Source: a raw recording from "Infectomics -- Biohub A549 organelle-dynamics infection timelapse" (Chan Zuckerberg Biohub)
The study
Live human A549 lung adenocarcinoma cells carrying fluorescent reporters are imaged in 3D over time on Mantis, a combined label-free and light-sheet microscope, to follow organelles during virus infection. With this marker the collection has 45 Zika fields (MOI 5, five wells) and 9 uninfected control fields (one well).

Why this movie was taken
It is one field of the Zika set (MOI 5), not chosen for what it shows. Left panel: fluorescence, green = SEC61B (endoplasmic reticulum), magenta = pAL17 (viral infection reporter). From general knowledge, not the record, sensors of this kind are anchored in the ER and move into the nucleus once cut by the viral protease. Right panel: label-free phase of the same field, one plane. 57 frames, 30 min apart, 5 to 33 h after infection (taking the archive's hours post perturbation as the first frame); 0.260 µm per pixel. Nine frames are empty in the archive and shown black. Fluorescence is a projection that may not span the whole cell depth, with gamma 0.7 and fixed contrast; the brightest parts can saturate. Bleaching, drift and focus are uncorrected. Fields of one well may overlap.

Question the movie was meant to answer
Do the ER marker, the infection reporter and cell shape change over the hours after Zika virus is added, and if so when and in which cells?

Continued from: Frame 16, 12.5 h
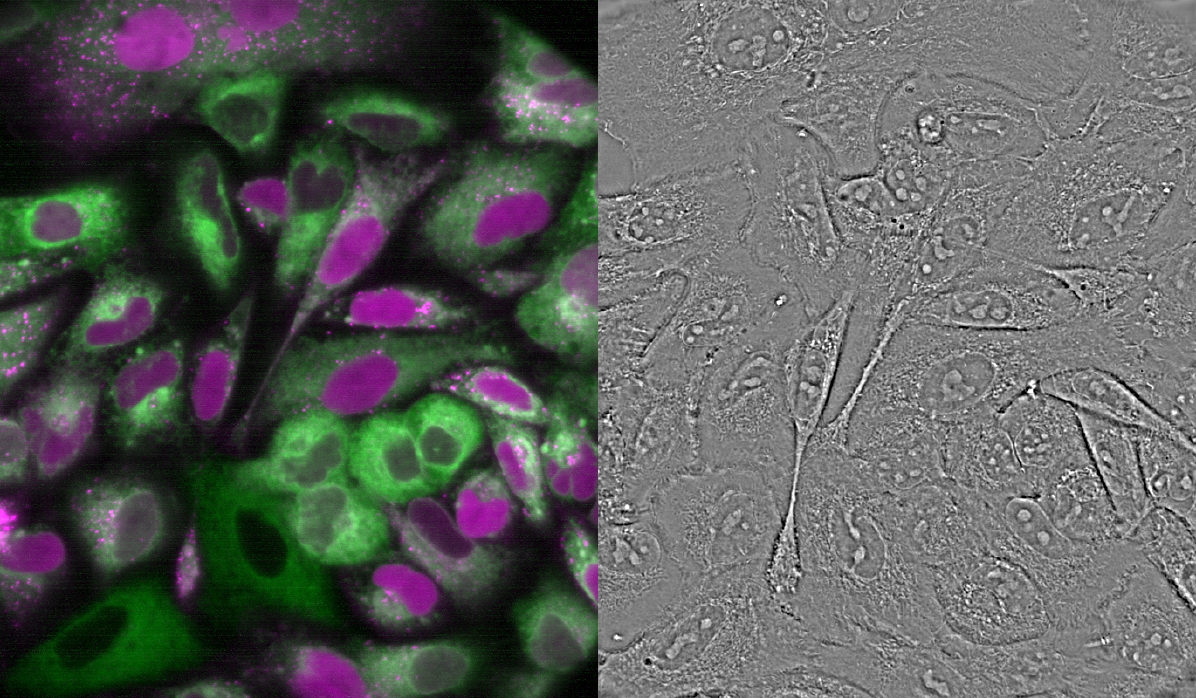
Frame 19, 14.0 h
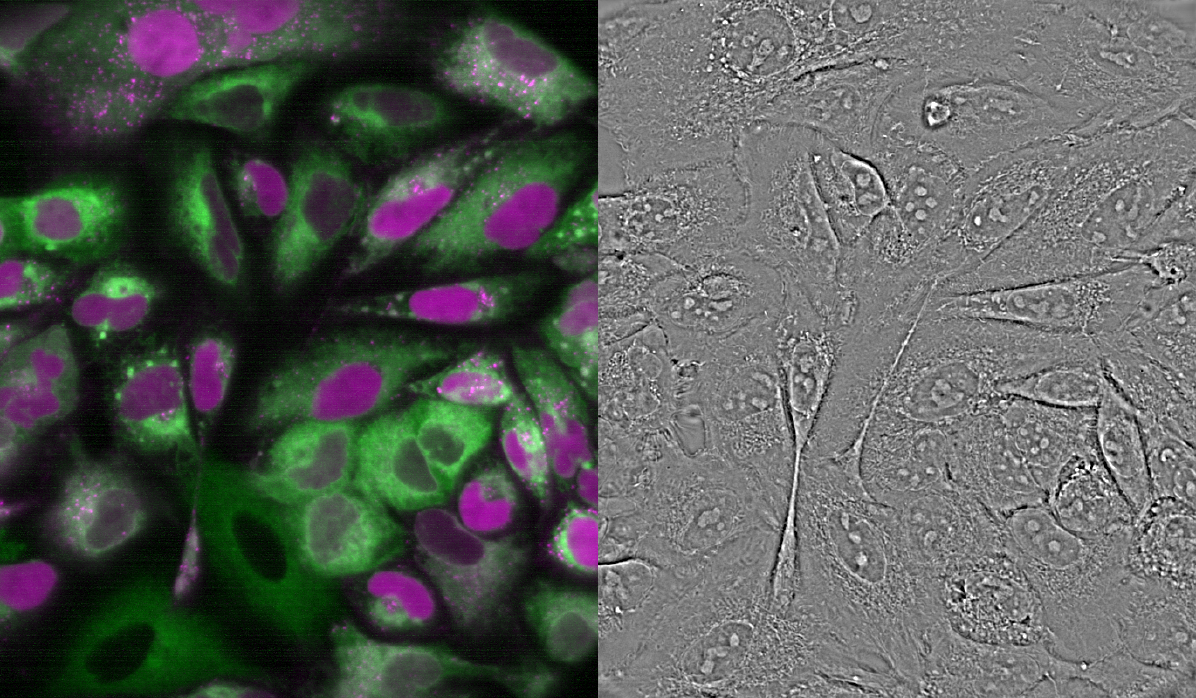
ER clustering spreads among cells that have already moved pAL17 into their nuclei. The large, flat upper cell has gone from nuclei dimmer than its cytoplasm at 5.0 h to nuclei about three times brighter. This sustained, opposite change in two compartments of one cell is hard to explain without cleavage of the sensor.

The lobed-nucleus cell's shallow notch deepens into a cup around a bright globule by 13.5 h, while phase shows more dark, dense granules there. The cell below it also cups its nucleus around a granular, two-marker cluster. Both have strong nuclear pAL17, which favours replication compartments, though vacuoles or endolysosomes pressing on soft nuclei would also fit. At left, another cell's SEC61B-rich patch becomes a compact, ring-like body above a two-lobed nucleus. Its lower neighbour and a right-edge cell show brighter SEC61B globules, perhaps ER whorls or aggregates.

Nuclear shape remains plastic: the heart-shaped nucleus in the upper centre smooths to an oval by 14.0 h. The spindle-shaped cell advances, its tail thinning to a strand still attached at its far end. A lower-right-edge cell contracts at 13.0 h but keeps a pAL17-filled nucleus, arguing against mitosis.

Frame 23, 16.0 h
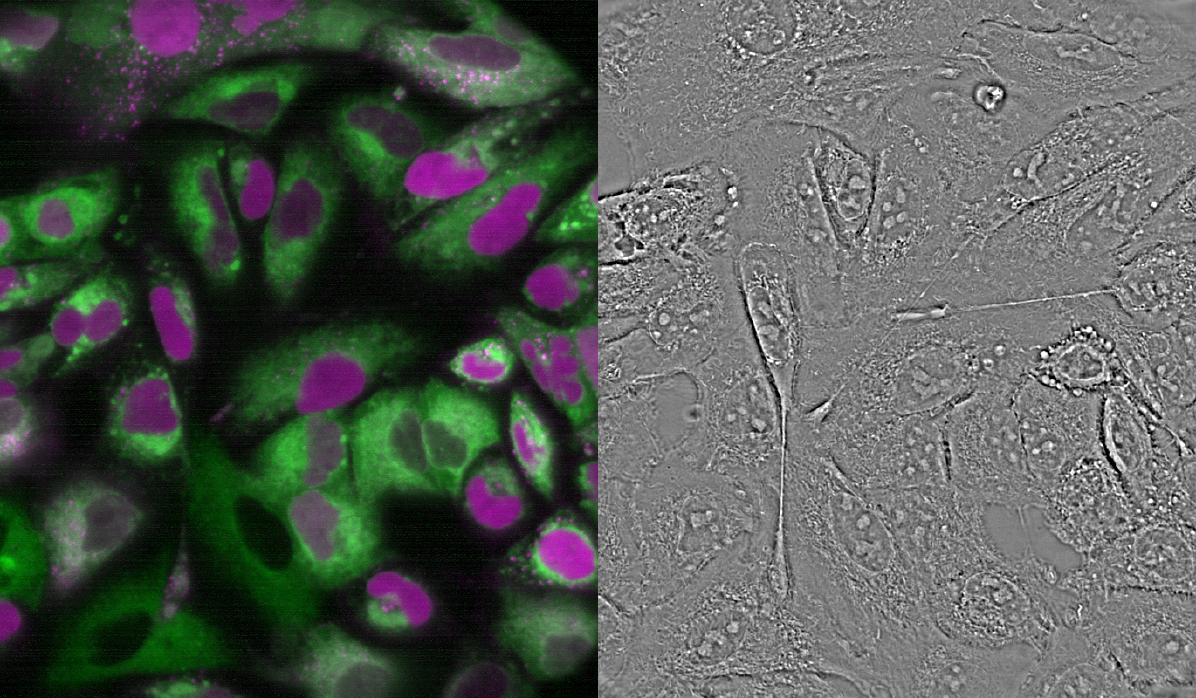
Early responders have now emptied most of their cytoplasmic pAL17, and later cells begin to convert. In the flat upper cell, lobed-nucleus cell and its sister, nuclear signal starts to fall while the cytoplasm falls faster, as expected if little uncut sensor remains and bleaching continues. In the lower centre, one of two sister cells born at 8.0 h raises its nuclear pAL17 by a third since 14.0 h as its cytoplasm loses over a third. The other's cytoplasm also dims around a steady nucleus. Overlying ER cannot explain such opposite changes.

The small, punctate cell right of centre twists and elongates through 15.0 h, then collapses by 16.0 h into a rounded, blebbing body. It keeps a pAL17-filled nucleus, now indented by bright SEC61B membrane, so detachment or stress is likelier than mitosis; viral injury remains possible.

A second spindle-shaped cell, below the first, advances to the right edge and compacts, its tail reduced to a strand ending in a still-adherent foot. At left the narrow cell moves up, stretching its tether to the punctate patch. A weakly labelled cell leaves from beneath the lobed-nucleus cell, opening a gap.

Both cup-shaped nuclei persist, whereas the left cell's SEC61B ring loosens.

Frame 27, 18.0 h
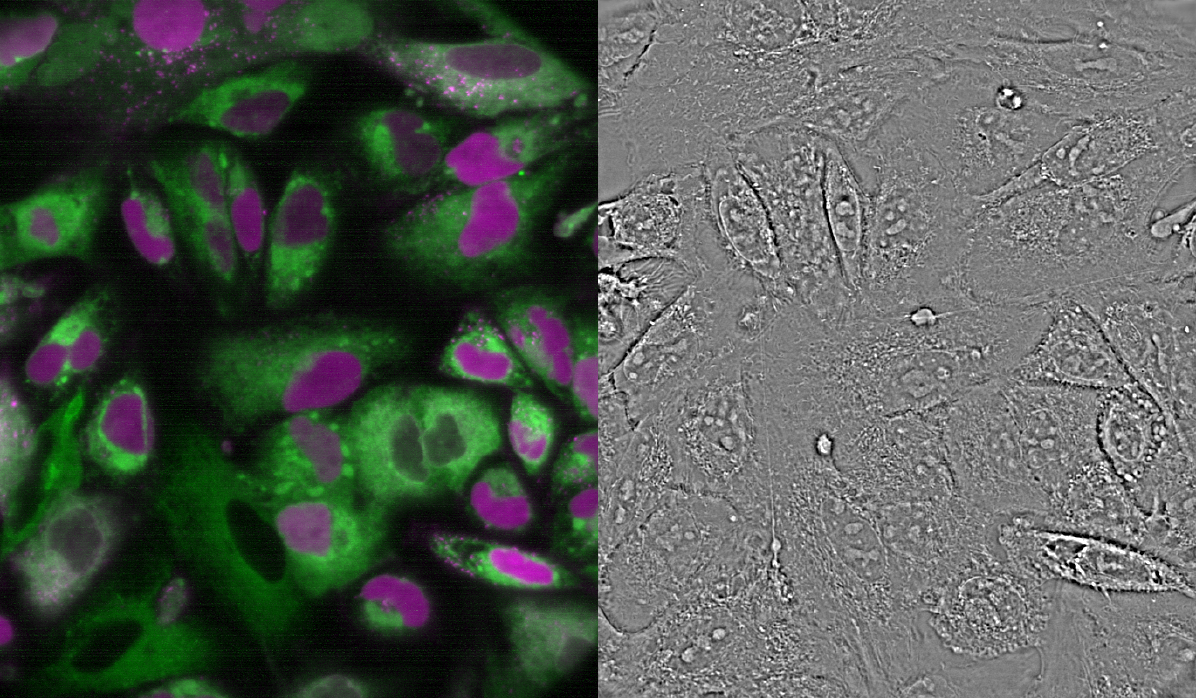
The two sister cells in the lower centre show cleavage and ER remodelling together. In the lower one, nuclear pAL17 rises by a further third since 16.0 h while the cytoplasm dims, so the nucleus is now about five times brighter; at 14.0 h the two were nearly equal. From 17.0 h its SEC61B also gathers into a ring with a dark core beside the nucleus, resembling the toroidal Zika replication compartment described in other human cells (PMC13517270). In the upper one, SEC61B breaks from an even haze into globules and short strands beside the nucleus from 17.0 h, and its nucleus is about three times brighter than its cytoplasm. The neighbouring pale pair keeps even ER and nuclei dimmer than cytoplasm, so exposure to virus and time alone do not produce this change.

The small collapsed cell right of centre respreads by 17.5 h with its indented nucleus intact, so its contraction was reversible. The lower-right cell instead narrows into a refractile spindle by 17.0 h while keeping its pAL17-filled nucleus, so this is not mitosis.

The narrow cell at left joins the upper group as its tether thins to a barely visible strand and the punctate patch compacts, suggesting severance at last. The other migrating cells' feet also round up, probably after tail rupture.

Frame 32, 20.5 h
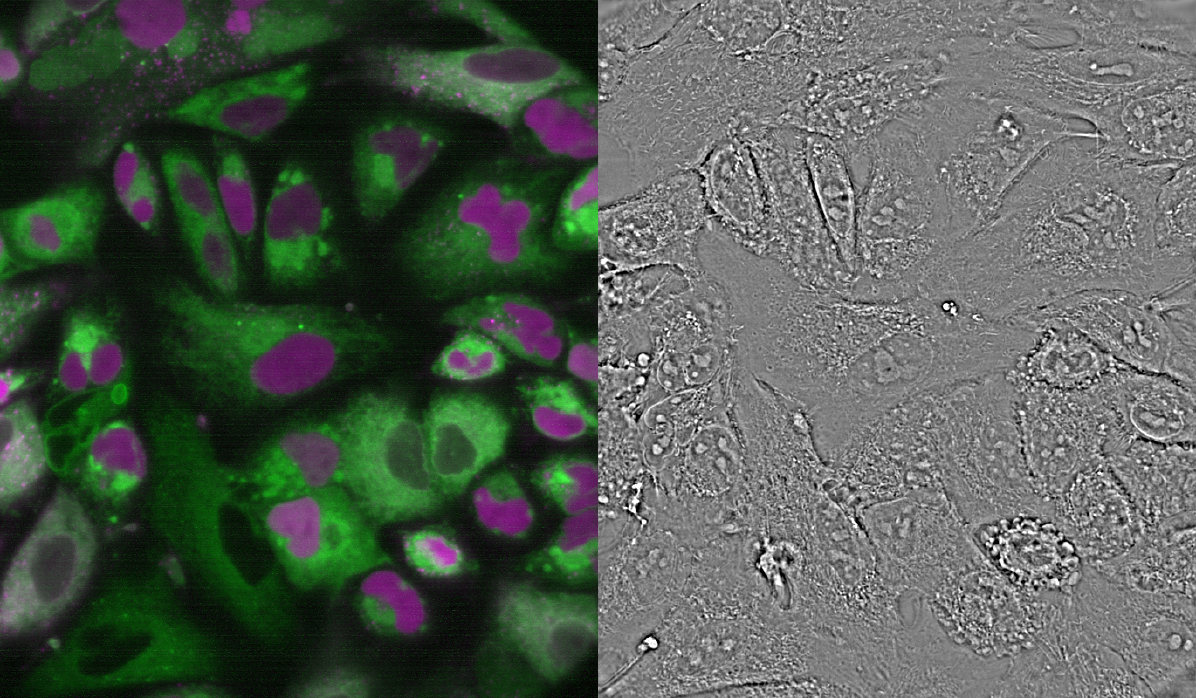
The elongated cell at left, which entered with bright SEC61B and almost no pAL17, vacuolates. From 18.5 h rounded, unlabelled spaces appear inside its body, and by 20.5 h they are large, with ER membrane outlining them and a small SEC61B ring beside them. Zika is known to cause ER-derived vacuoles and paraptosis-like death in other cells (PMC6971992). Other stress would also fit, and a cell without sensor cannot report infection.

The lower-right spindle contracts by 18.5 h into a compact, refractile cell. It blebs vigorously from 19.5 h while keeping a small nucleus that has been pAL17-rich since 13 h; two hours without division or respreading suggest serious stress or early death.

The lower sister in the lower centre advances clearly: its nuclear pAL17 gains another third since 18.0 h, to about eight times its cytoplasm, and by 20.5 h the nucleus is notched beside the ER ring. Its upper neighbour keeps SEC61B globules. The adjacent pale pair retains even ER and pAL17-poor nuclei, so these changes are not field-wide. At upper right, a bean-shaped nucleus that took up pAL17 between 10 and 14 h becomes deeply multilobed, so here lobing follows probable infection.

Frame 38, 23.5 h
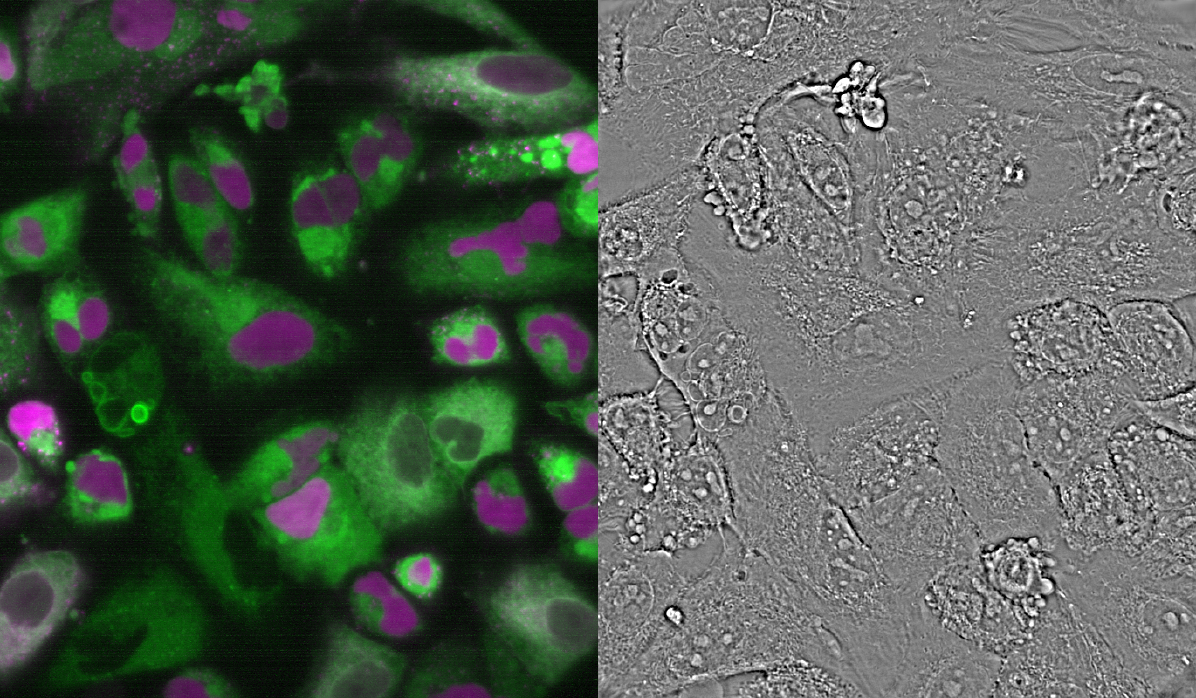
Several probably infected cells are now failing, and more nuclei are being deformed by ER. The SEC61B-rich cell at upper left of centre stays spread with a smooth nucleus through 22.0 h, then collapses by 22.5 h into a cluster of ER-filled blebs. An hour later it remains refractile, without respreading daughters, so apoptosis is likelier than mitosis. Its labelling was dim, but its nucleus had become nearly four times brighter than its cytoplasm. The first spindle-shaped migrating cell, long pAL17-rich in its nucleus, blebs at the upper-right edge by 21.5 h. Another cell enters there from 22.0 h with large SEC61B globules beside an intensely pAL17-bright nucleus, still only partly in view. The lower-right blebbing cell keeps shrinking.

In the upper centre, ER consolidates below a nucleus that a SEC61B-lined fold crosses from 22.5 h. The right cell of the pale pair develops an ER-filled nuclear indentation but stays pAL17-poor. Viral remodelling could do this, but so could stress. In the lower centre, the strongly converted cell's nuclear pAL17 rises by roughly another quarter, and its sister's nucleus is squeezed beside a large ER mass. The left cell's vacuoles shrink to small SEC61B rings.

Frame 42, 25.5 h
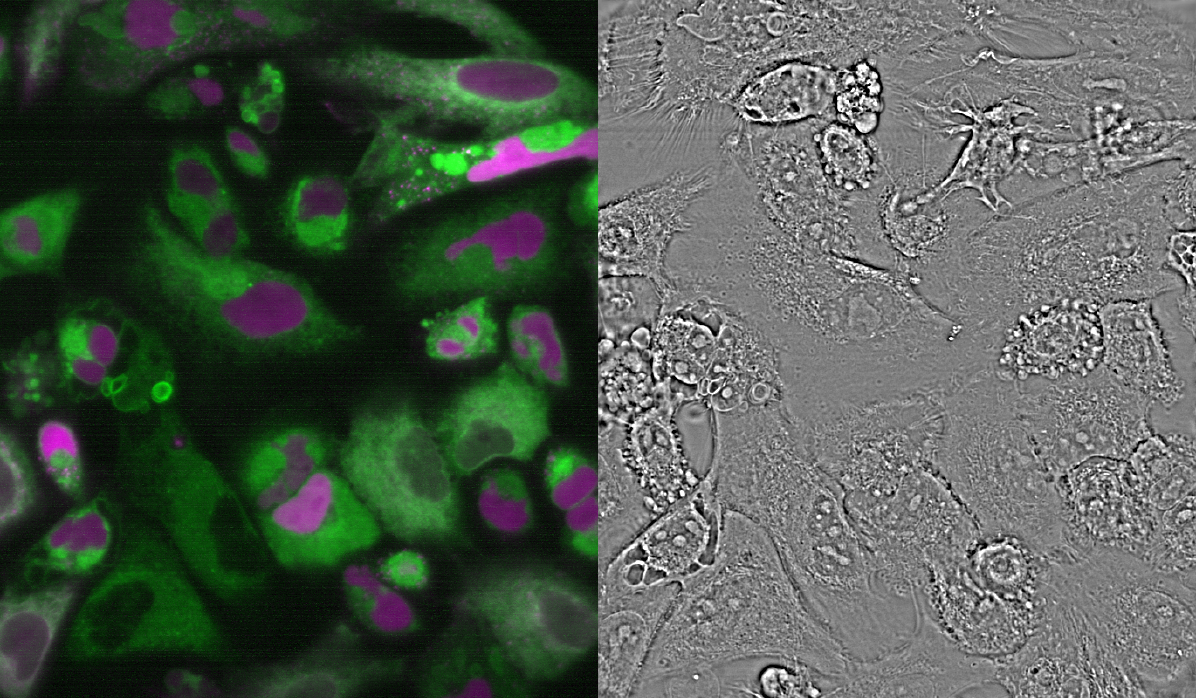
Cell failure now spreads through the upper layer. The multilobed-nucleus cell in the upper centre contracts by 24.5 h, then loses its distinct nucleus and most pAL17 by 25.0 h, leaving a dim SEC61B sheet and a spiky, refractile remnant. Failure to round makes lysis likelier than mitosis. At 25.5 h the large, flat, multinucleate cell, one of the first to convert, pulls back from its margin on a brush of retraction fibres, and a small cell beside it has rounded around clear vacuoles. The lower-right blebbing cell loses nuclear pAL17 by 24.5 h inside a compact ER shell, probably because its nuclear envelope has become leaky. Right of centre, the small cup-nucleus cell shrinks and blebs as its nuclear lobes become small bodies, suggesting late injury.

The upper-right edge cell proves to have a large, elongated, intensely pAL17-bright nucleus beside massive SEC61B globules, a strong infection candidate although its nuclear rise was never seen. Just above it, a spread cell with cytoplasmic pAL17 begins to convert: its nuclear signal rises by almost half from 23.5 to 25.5 h. In the pale pair, the right nucleus's ER-filled indentation opens out by 24.5 h, so such deformation can reverse. The strongly converted lower-centre cell keeps its pAL17-rich nucleus without further rise.

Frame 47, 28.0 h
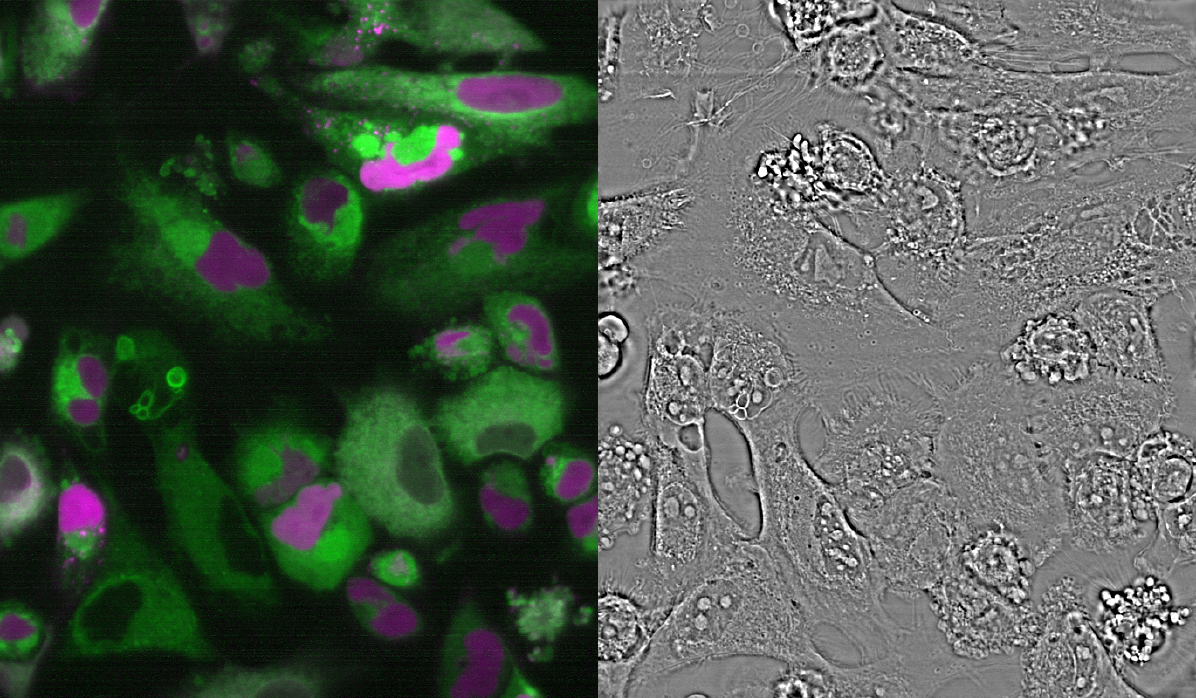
Abrupt cell death now runs alongside slower nuclear deformation. The large, flat multinucleate cell is lost from its place by 26.0 h, leaving bare substrate and a faint residue. Left of the upper centre, the SEC61B-rich cell holding two pAL17-positive nuclei is spread at 26.5 h, but by 27.0 h it is a cluster of ER-filled blebs without those nuclei. Though dim, those nuclei had become over three times brighter than their cytoplasm, so viral killing is plausible for both. At lower right, a large, pale cell with a smooth nucleus at 27.5 h does the same by 28.0 h; its pAL17 had stayed cytoplasmic, so sensor cleavage does not precede every death.

The strong infection candidate survives: its intense nucleus shortens and curves around the SEC61B globules, as if packed ER were deforming it. The spread cell above it keeps converting, its nucleus now about two and a half times brighter than its cytoplasm. At lower left, a small cell keeps a very pAL17-rich nucleus beside an ER clump, without brightening further. In the central cell, which converted between 9 and 14 h, a smooth oval nucleus becomes notched beside dense ER by 28.0 h. The left cell's SEC61B-lined vacuoles persist, so vacuolation is not immediately lethal.

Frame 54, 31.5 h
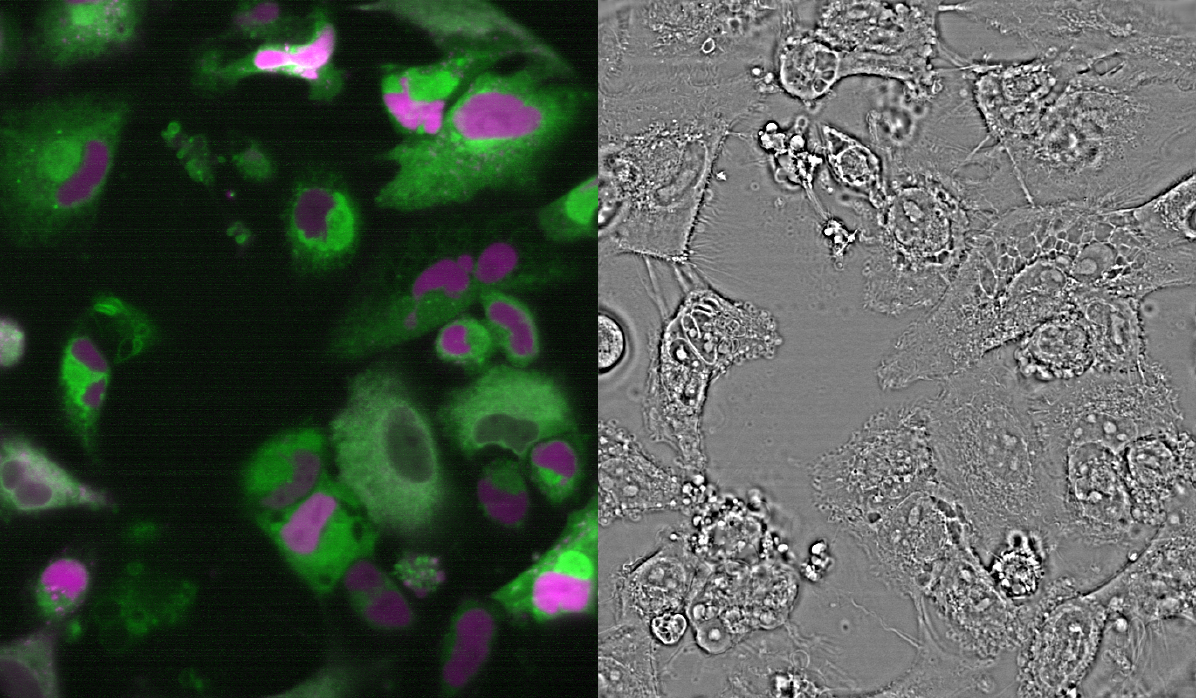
Two cells at lower left that carried almost no pAL17 fail quickly. The triangular one contracts at 29.0 h and is a blistered body by 29.5 h. Its elongated neighbour collapses onto retraction fibres by 30.5 h. Their ER signal fades to dim debris by 31.5 h, so death with membrane rupture is likely. Without sensor these cells could not have reported infection, so their cause of death is open. Above them, the SEC61B rings belong to the left vacuolated cell, which shrinks against the body with the two-lobed nucleus.

Cells combining intense nuclear pAL17 with dense SEC61B globules now look like a recurring state: one enters at the top by 29.0 h and another at lower right by 30.5 h. Infection fits best, although their rises occurred out of view. The top cell's nucleus shrinks and bends by 31.0–31.5 h, and the original strong candidate's becomes more compact and lobed, suggesting late injury. The latter's neighbour continues a rise under way since about 24 h, its nucleus gaining a third since 28.0 h while the cell stays spread, so compaction cannot explain it.

Right of centre, a spread cell's cytoplasm becomes honeycombed, probably by vacuoles, while its nucleus appears to separate into two lobes. The small blebbing cell below it smooths again, so blebbing can reverse.

